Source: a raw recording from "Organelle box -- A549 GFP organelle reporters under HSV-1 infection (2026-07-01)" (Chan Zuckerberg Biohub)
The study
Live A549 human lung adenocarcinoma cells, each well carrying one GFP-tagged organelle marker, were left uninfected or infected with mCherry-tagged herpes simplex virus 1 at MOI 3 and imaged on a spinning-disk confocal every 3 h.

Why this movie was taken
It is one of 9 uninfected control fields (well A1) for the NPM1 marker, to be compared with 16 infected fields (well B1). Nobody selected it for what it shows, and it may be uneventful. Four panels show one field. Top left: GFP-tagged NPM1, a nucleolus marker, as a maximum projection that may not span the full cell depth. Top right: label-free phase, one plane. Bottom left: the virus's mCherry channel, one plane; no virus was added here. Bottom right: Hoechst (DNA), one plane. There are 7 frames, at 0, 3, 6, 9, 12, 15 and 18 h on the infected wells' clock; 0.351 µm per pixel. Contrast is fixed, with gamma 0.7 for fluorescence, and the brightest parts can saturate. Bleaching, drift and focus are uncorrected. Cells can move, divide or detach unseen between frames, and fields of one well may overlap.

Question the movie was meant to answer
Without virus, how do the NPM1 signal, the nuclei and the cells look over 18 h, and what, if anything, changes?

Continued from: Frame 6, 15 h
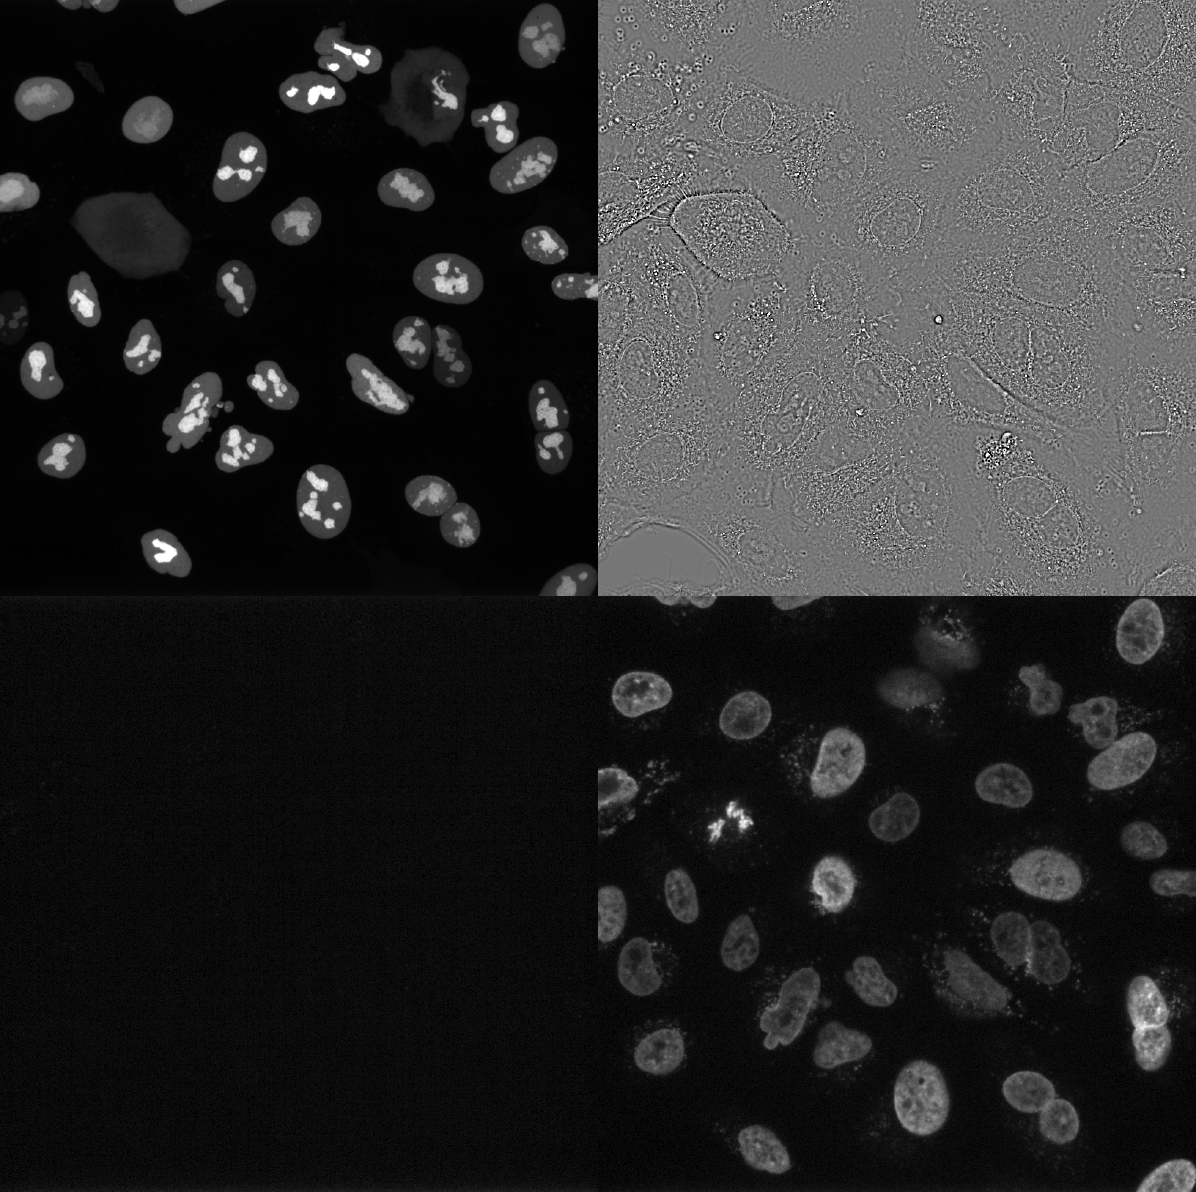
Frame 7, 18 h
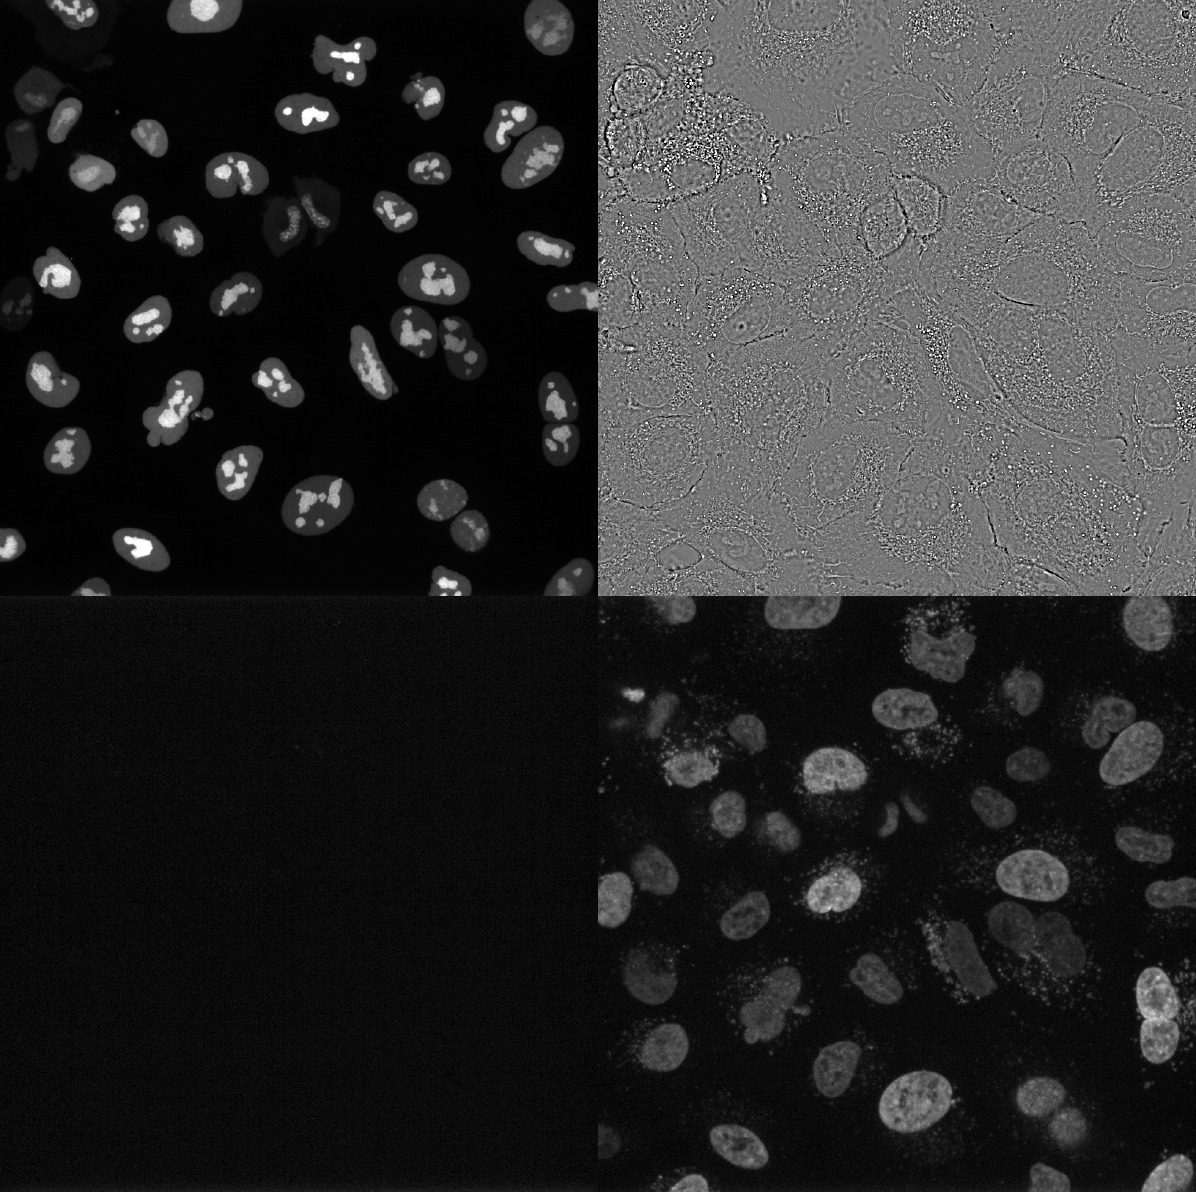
Uninfected cells keep dividing, and some are caught rebuilding their nuclei. Two small, closely apposed cells near the centre, where an interphase nucleus sat at 15 h, hold crescent-shaped chromatin masses with granular NPM1 over them and a faint remainder in the cytoplasm. This is probably telophase, with NPM1 being re-imported before mature nucleoli form; some may still coat the chromosomes, as known from other work (PMC4032110). In the crowded upper left, two adjacent rounded cells each have diffuse NPM1 with a brighter patch over chromatin, dense in one and faint in the other's single Hoechst plane. The paired pattern suggests a second, earlier telophase, though blebs nearby leave death possible.

The 15 h prometaphase cell has given way to two nuclei with compact nucleoli, so its clumped chromosomes did not block exit. An interphase nucleus to the right has been replaced by a smaller pair. So, probably, has one in the upper left with weak nucleolar contrast: two nuclei, each with about half its area and NPM1, keep that weak contrast.

The leaky lobed nucleus has recovered: its cytoplasm has cleared and compact nucleoli have returned, supporting transient envelope rupture and repair. Late mitotic exit is unlikely, because its cytoplasm was already clear at 12 h. The abutted lower pair has less nucleolar contrast, perhaps from focus or early disassembly.

The sheet is nearly closed and mCherry remains essentially blank: without virus, nucleolar loss is mainly mitotic and reversible.

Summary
A549 nucleoli are condensates around active rDNA. From other work, NPM1 scaffolds their outer region, mitotic kinases disperse it when rDNA transcription stops, and it returns as daughter nuclei re-form. This uninfected field ran that cycle repeatedly. Mitotic cells spread NPM1 evenly through the cell around condensed chromosomes at 0, 6, 9 and 15 h, and paired nuclei with nucleoli stood in or beside their places one frame later. At 18 h two apposed daughters, probably in telophase, show granular NPM1 gathering over crescent-shaped chromatin, and a second rounded pair looks similar but earlier. About five further divisions, three by 15 h and two by 18 h, are inferred from single nuclei replaced by pairs; the three by 15 h were preceded by loosened nucleoli at 12 h. Interphase cells otherwise kept their nucleoli while moving, and in one nucleus they apparently fused into a V-shaped body by 15 h. One lobed nucleus leaked NPM1 at 15 h and recovered by 18 h. Nuclei in view rose from roughly 27 to 45, through division and probably migration, and open ground fell from about a fifth of the field to almost none.

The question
The movie answers it clearly for NPM1 behaviour and partly for signal strength. Without virus, interphase nuclei keep bright, irregular nucleoli throughout, typically about four times brighter than the nucleoplasm at both 0 and 18 h. Two other control fields behave alike, whereas in one infected field this ratio falls from about 3.7 to 1.6. Dispersal is mainly mitotic and reverses within one 3 h interval (0 to 3, 6 to 9, 9 to 12, 15 to 18 h). The exception is the leaky interphase nucleus at 15 h. Cells stay spread and become crowded, with no obvious widespread death, although the rounded pair in the upper left at 18 h is not certainly mitotic. mCherry stays flat. The most Hoechst-bright nucleus loses about two thirds of its signal, and nucleolar NPM1 in followed non-dividing nuclei falls by roughly 10 to 45%. Bleaching could explain both, but it and focus are uncorrected, and this is one of nine fields.

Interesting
1. An uncondensed, lobed nucleus released NPM1 at 15 h and recovered by 18 h. This could be envelope rupture and repair, and it could mimic viral dispersal. I am moderately confident: its nucleoli had re-formed and its cytoplasm was clear at 12 h, and another control field has a lobed nucleus whose cytoplasmic NPM1 at 0 h is gone by 6 h. An NLS reporter with a BAF or ESCRT-III marker, imaged every few minutes, would test it.

2. Both daughters of the 6 h mitosis still have unusually bright nucleoli at 18 h. This weakens my 9 h suggestion that brief reassembly or incomplete flattening explains it; lasting differences in NPM1 level or nucleolar compaction are possible. They stand out partly because many older nucleoli dimmed while theirs did not. The persistence is clear, the cause uncertain. Lineage tracking with integrated z-stack intensity, FRAP and nascent rRNA labelling would help.

3. The first post-mitotic pair stays abutted from 3 to 18 h, so it may be one binucleate cell after failed cytokinesis. However, phase shows a line between the nuclei at 9, 12 and 15 h that could be a cell border. A similar line separates an abutting pair whose NPM1 levels differ about twofold, and which therefore probably does not share one cytoplasm. That favours two cells, but touching envelopes might look alike; a membrane dye with a midbody marker would decide.

